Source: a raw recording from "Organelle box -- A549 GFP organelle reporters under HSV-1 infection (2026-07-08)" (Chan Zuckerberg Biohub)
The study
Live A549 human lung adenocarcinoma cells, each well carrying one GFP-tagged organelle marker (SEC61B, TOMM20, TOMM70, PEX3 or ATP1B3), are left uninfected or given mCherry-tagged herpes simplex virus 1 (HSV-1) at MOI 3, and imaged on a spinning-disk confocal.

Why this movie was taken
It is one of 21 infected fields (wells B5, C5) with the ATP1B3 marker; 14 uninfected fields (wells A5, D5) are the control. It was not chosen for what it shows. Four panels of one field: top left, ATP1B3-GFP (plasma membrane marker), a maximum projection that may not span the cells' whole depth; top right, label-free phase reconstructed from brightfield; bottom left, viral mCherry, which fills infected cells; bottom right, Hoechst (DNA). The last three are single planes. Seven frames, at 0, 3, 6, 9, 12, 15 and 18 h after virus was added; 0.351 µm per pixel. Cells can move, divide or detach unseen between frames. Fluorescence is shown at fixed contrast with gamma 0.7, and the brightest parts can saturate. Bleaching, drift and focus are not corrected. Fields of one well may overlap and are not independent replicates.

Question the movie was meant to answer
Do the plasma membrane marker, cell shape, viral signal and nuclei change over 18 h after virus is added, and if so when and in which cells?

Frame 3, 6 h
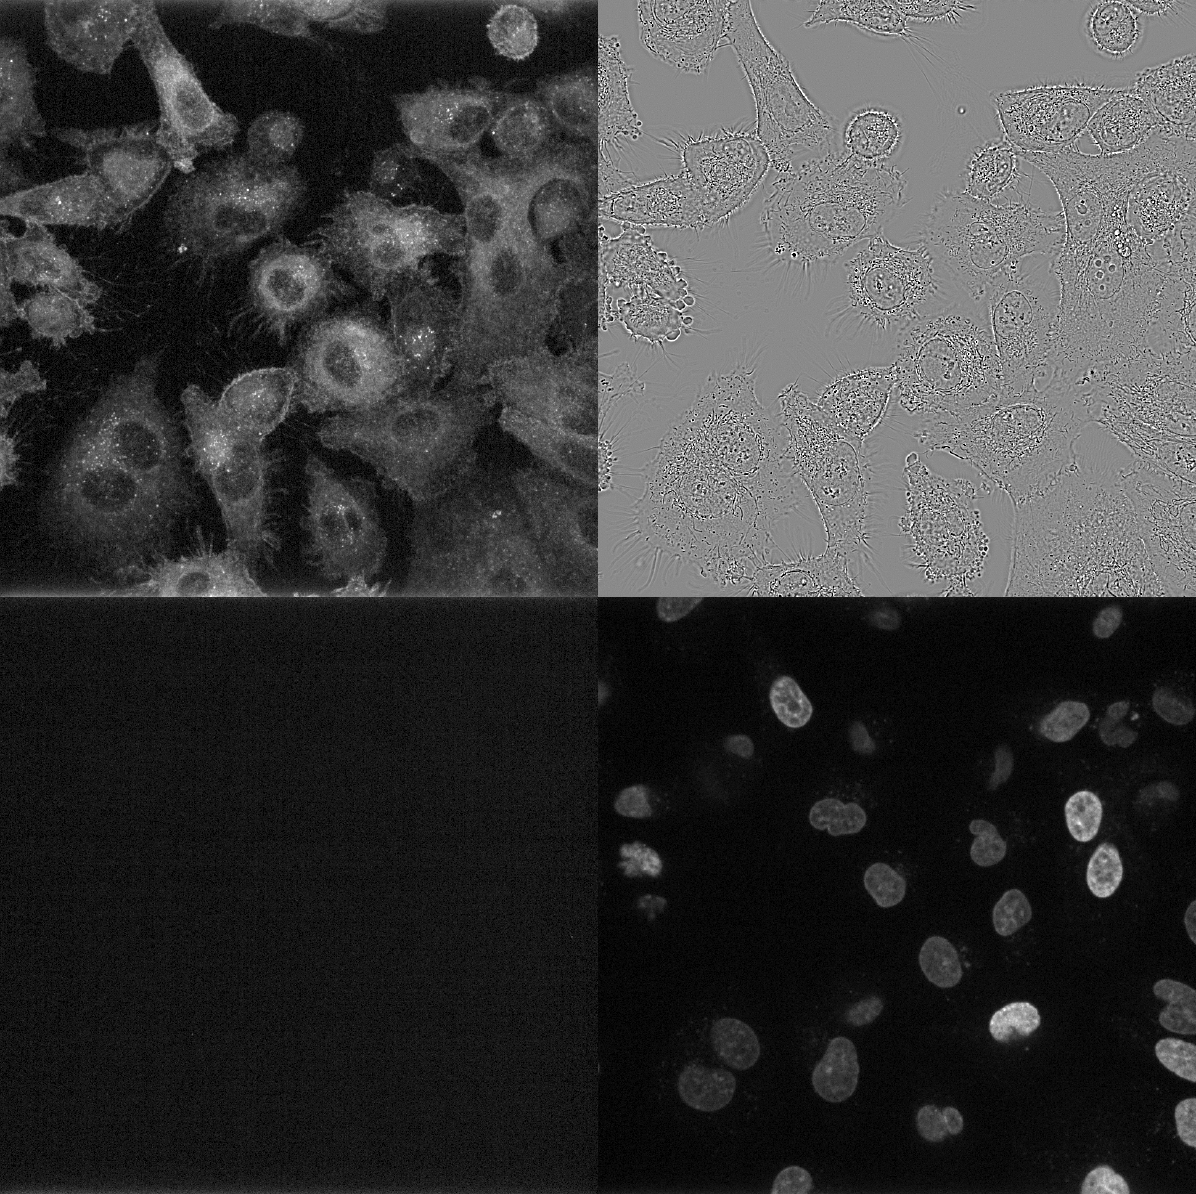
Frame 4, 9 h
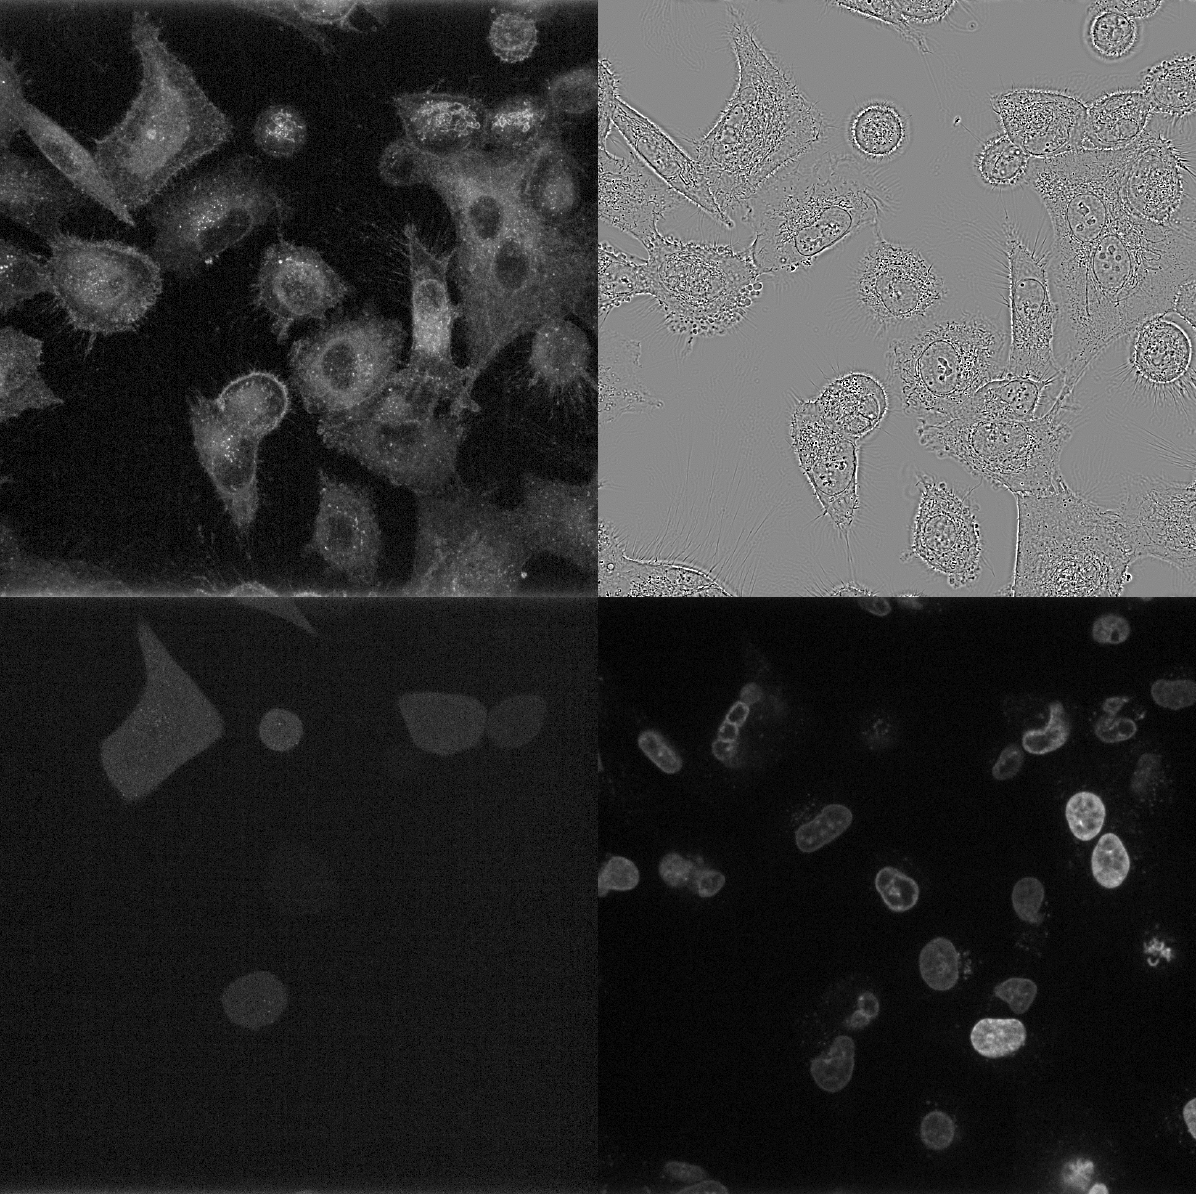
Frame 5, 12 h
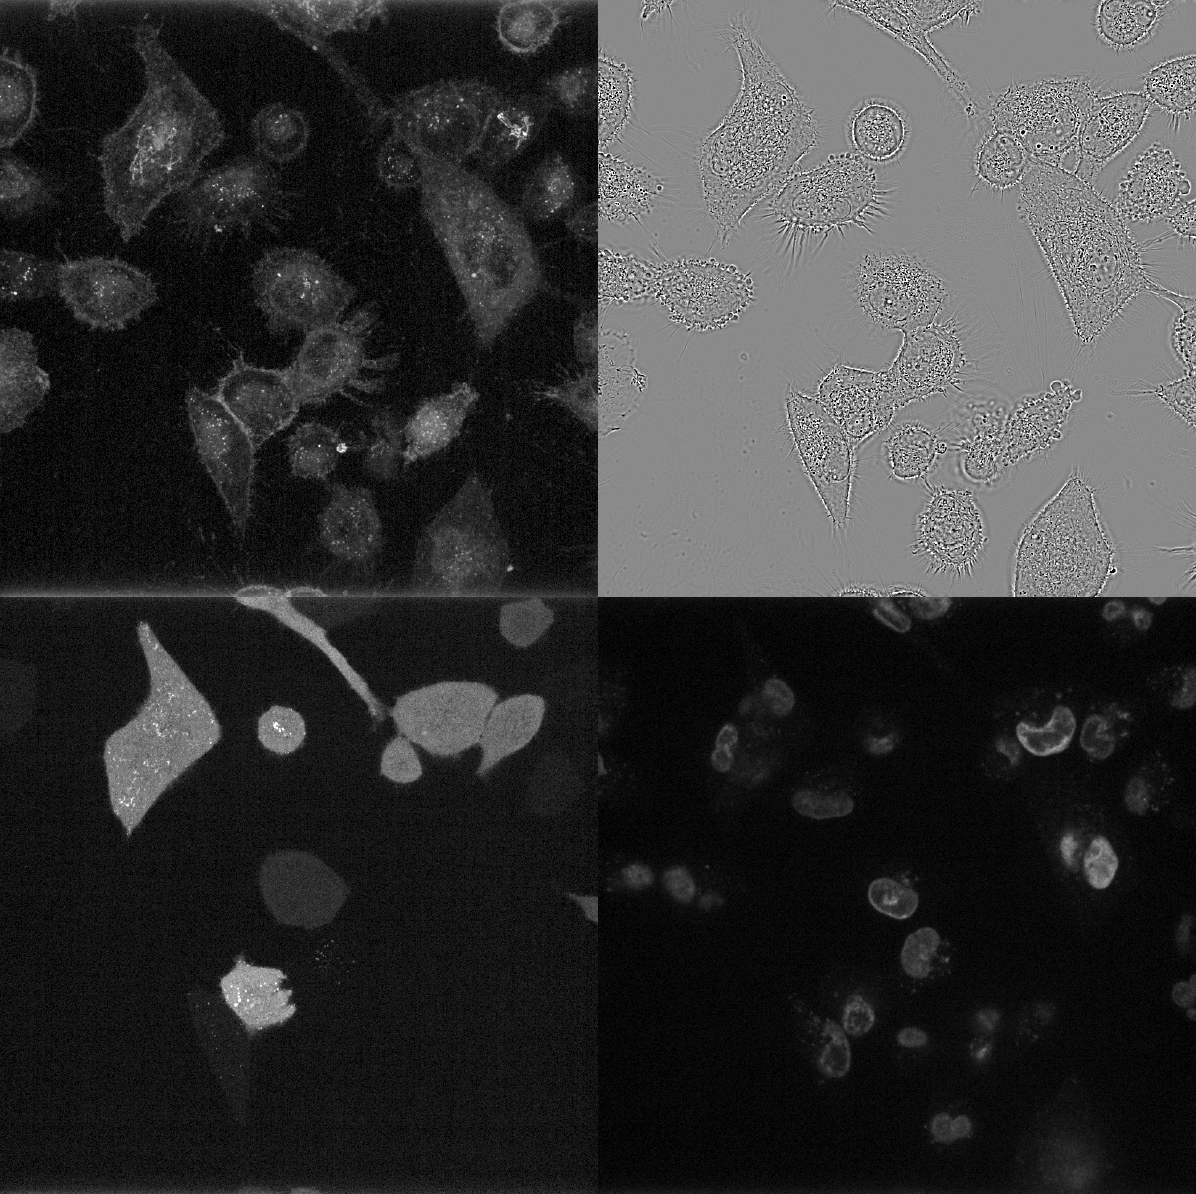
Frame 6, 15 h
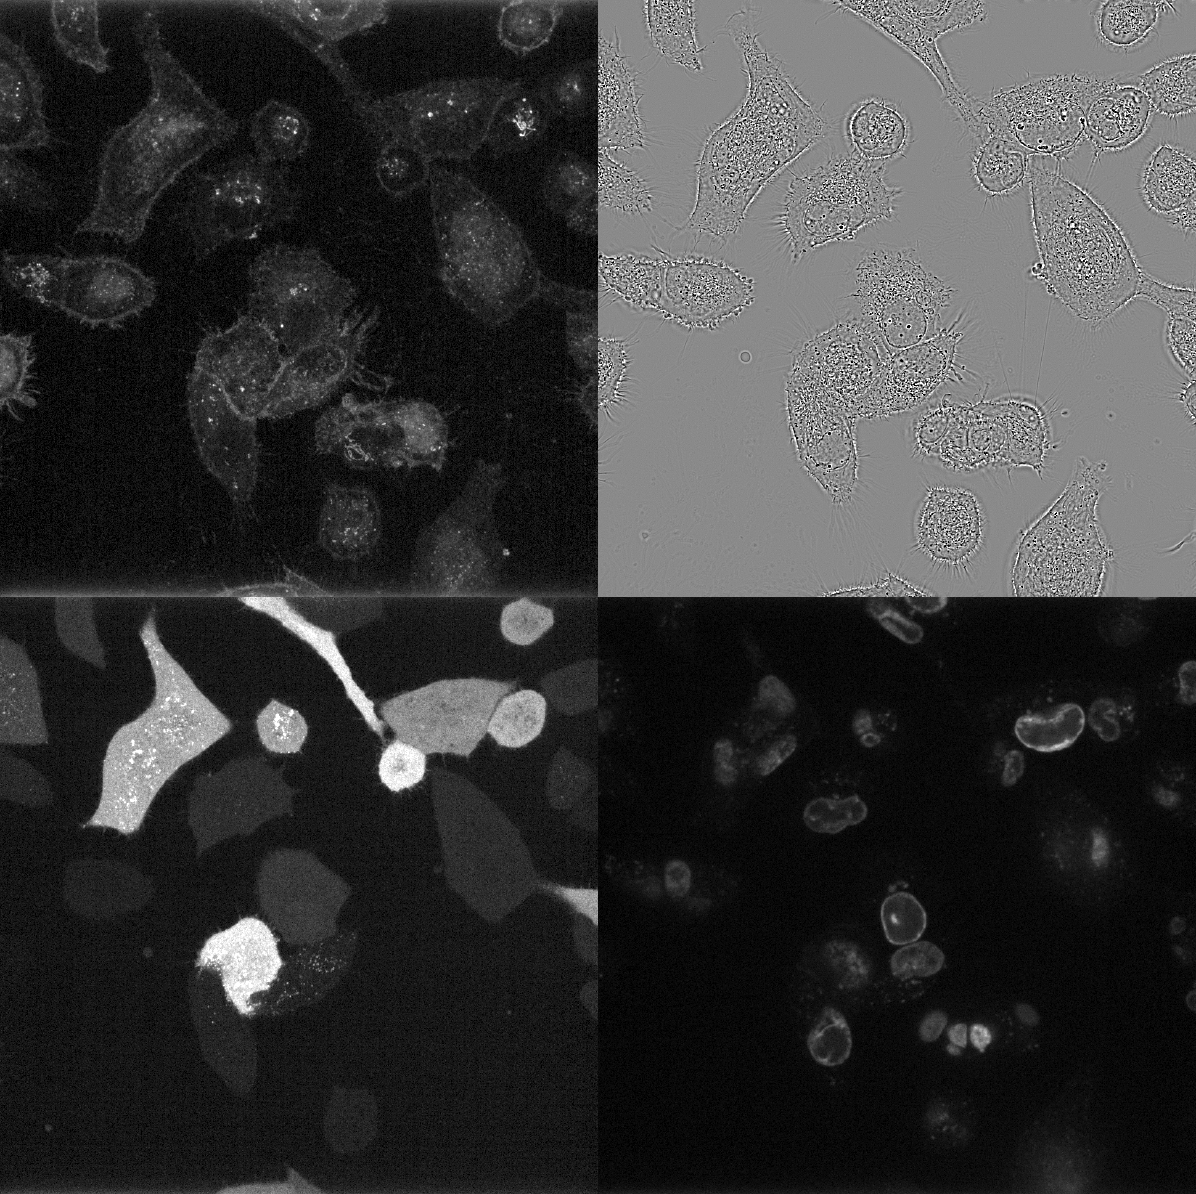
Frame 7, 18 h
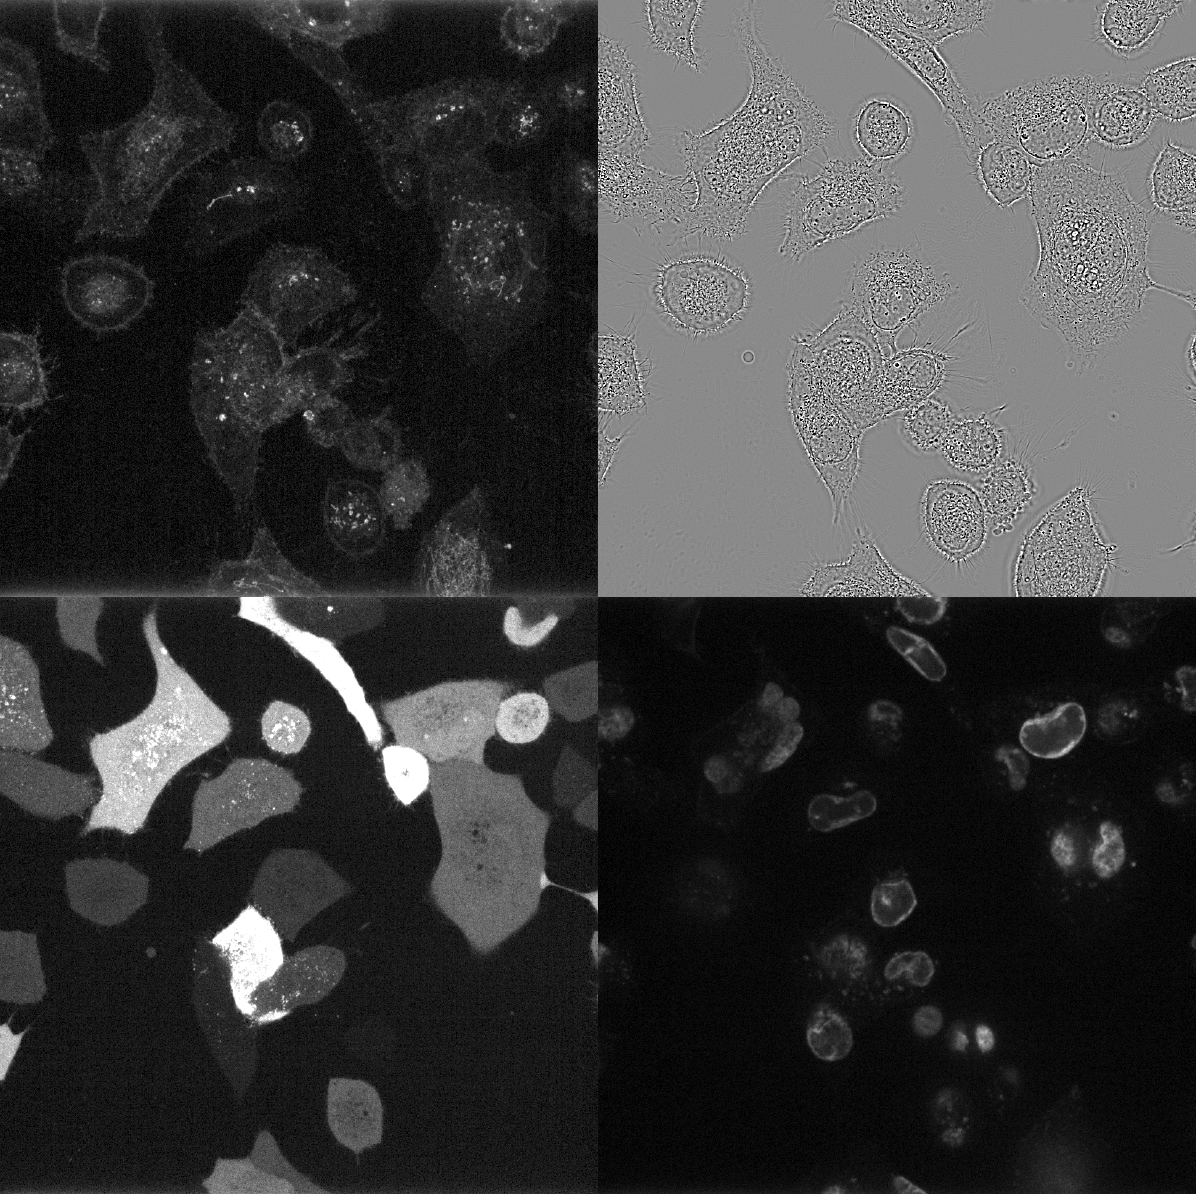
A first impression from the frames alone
Retraction comes before any visible reporter and is partly reversed while viral expression is high. Seen: many cells pull in at 6 h, leaving ATP1B3-positive retraction fibres, although no cell shows mCherry until 9 h. The brightest cell and the elongated right-hand cell later re-spread and make contacts while reporter is strong or rising. Known: HSV-1 rounding is usually read as a progressive cytopathic effect. Inference: the early contraction may be an entry, immediate-early or paracrine stress response that infected cells can recover from, separate from late cytopathic rounding. Reporter maturation delay could explain part of the lead.

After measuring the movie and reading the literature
Infected cells shrink before the viral reporter shows
In all four infected fields examined, human lung cells given herpes simplex virus pulled in by 6 to 9 hours, before most of them visibly glowed with the viral reporter, while two uninfected fields kept filling in; a few infected cells later flattened again, but most did not.

No test of cause is possible here: there is no immediate-early reporter, inactivated virus, confirmed virus-free inoculum or inhibitor. What follows is timing and shape only.

The first reader claimed that cells retract before the viral reporter appears, and that retraction partly reverses while viral expression is high. The first holds, with a looser clock; the second holds for very few cells.

Cells given HSV-1 spread slightly or hold from 0 to 3 h, then lose ground. In the main field, phase-measured coverage fell from 0.88 at 3 h to 0.78 at 6 h, 0.64 at 9 h and 0.53 at 12 h, leaving retraction fibres. By 9 h, 4 of 4 infected fields had lost area and 2 of 2 uninfected fields had gained it, at every mask setting tried. At 6 h, however, only 2 of 4 infected fields had clearly lost area; C5_6 had lost none. GFP dims and is a projection, but single-plane phase shows the same loss.

In the main field no mCherry is above background at 6 h. Across the four infected fields, 3-12% of cell area is positive at 9 h and 39-76% at 18 h; two fields have a cell or two faintly positive at 6 h. Among 12 main-field cells followed by eye, not blind, 6 were retracted at 6 h, and all 10 that later lit up looked retracted first; two retracted and stayed dark. Retraction therefore precedes visible reporter. It is not shown to precede viral gene expression, because the promoter is unknown and maturation adds delay.

Re-spreading is well measured in one cell. The right-hand binucleate cell was broad at 6 and 9 h, so it took no part in the 6 h contraction. It retracted by 15 h, then grew from about 1300 to 2160 µm2 by 18 h as mCherry rose, on an outline that scales with brightness. Two cells in C5_6 plausibly do likewise. The brightest cell gained little and lost part again; the lower-edge cell did not recover. No field clearly recovers from 12 to 18 h: one gains 1.5-4 points, one is flat and two fall.

The best reading is early, unsynchronised cytopathic shape change ahead of a late-visible reporter, after which individual adherent cells still change shape. The nearest paper opened reports HSV-1 effects in HeLa from 8-10 h and no volume oscillation (PMC6249643). ICP0 action on microtubules (PMC2882321) and pUL7-pUL51 protection of adhesions (PMC5215335) make early retraction and later persistence plausible, but neither is tested here. Entry-triggered or paracrine contraction is not excluded.

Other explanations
1. Handling, medium or imaging stress as main cause: about 5%. Against: 2 of 2 uninfected fields spread on the same schedule. An effect of inoculum fluid is not excluded; the record does not say whether controls received it. 
2. Paracrine response in uninfected bystanders: about 10%. For: retraction without reporter, including 2 followed cells that stay negative to 18 h. Against: 10 of 12 followed cells later light up. Not testable without an early viral marker, and secondary infection could light bystanders later. 
3. Entry effect without viral gene expression: about 10%. Against: coverage rises or holds from 0 to 3 h in all 4 infected fields, so no fast contraction; a delayed one is not excluded. 
4. Display, projection or plane artefact. GFP dims (main mean grey 79 to 27) and is a projection that may miss depth, but single-plane phase shows the same loss at all 9 mask settings for 9 h, so retraction is not produced by it. Focus or thickness changes could still alter phase texture. For re-spreading, a single mCherry plane can cut a tall cell and a flat cell at different widths; phase outlines agree in the right-hand cell, so an artefact is unlikely there but open for the brightest cell. 
5. Fusion or misidentity: the upper-left bright cell has several nuclei from 9 h, and one C5_6 candidate has two. The right-hand cell has two from 3 h on and keeps a sharp mCherry boundary.

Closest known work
Nearest opened: PMC6249643 (passages): live label-free imaging of HSV-1-GFP in HeLa, MOI 10, CMV-driven GFP; CPE from 8-10 h, surface roughening at 16 h, no volume oscillation for HSV-1, whereas vaccinia cells shrink and recover. Same: HSV-1 shape change over 0-16 h. Different: cell line, volume not adherent area; a reporter lead and re-spreading of single HSV-1 cells are not in the passages read. It cites early rounding and late flattening as known for vaccinia. Left as new: onset by 6-9 h ahead of this reporter in A549, and one measured (two plausible) re-spreading cells. 
PMC5215335 (passages): pUL7-pUL51 stabilises focal adhesions and slows rounding in HSV-1 cells. Same: adhesion of infected cells is actively maintained. Different: no retraction-then-re-spreading in passages read. 
PMC2882321 (passages): ICP0 moves to the cytoplasm after about 5 h and dismantles microtubules. Possible mechanism; no cell area in passages read. 
PMC2794559 (not opened, abstract only): vaccinia F11 and RhoA signalling; another virus. 
PMC13431605 (not opened, abstract only): HSV-1 US3 drives F-actin remodelling.

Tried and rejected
GFP absolute-threshold area was confounded by dimming, and the loose phase threshold kept fibres and halos; replaced by relative GFP and opened phase masks, varied over 9 settings. Automated mCherry segmentation split or merged touching and newly lit cells; ratios of 2 or more dropped and the upper-left-of-right cluster ratios ignored. Right-hand cell re-measured with a brightness-relative outline. Cell near (240, 200) dropped as re-spreading evidence. Per-nucleus mCherry at 6 h gave no usable pre-signal; control nuclei reach similar top values. Per-cell dating was done by eye for 12 cells in the main field only, not blind; identities across 3 h steps are assumed. Searches found no direct match.

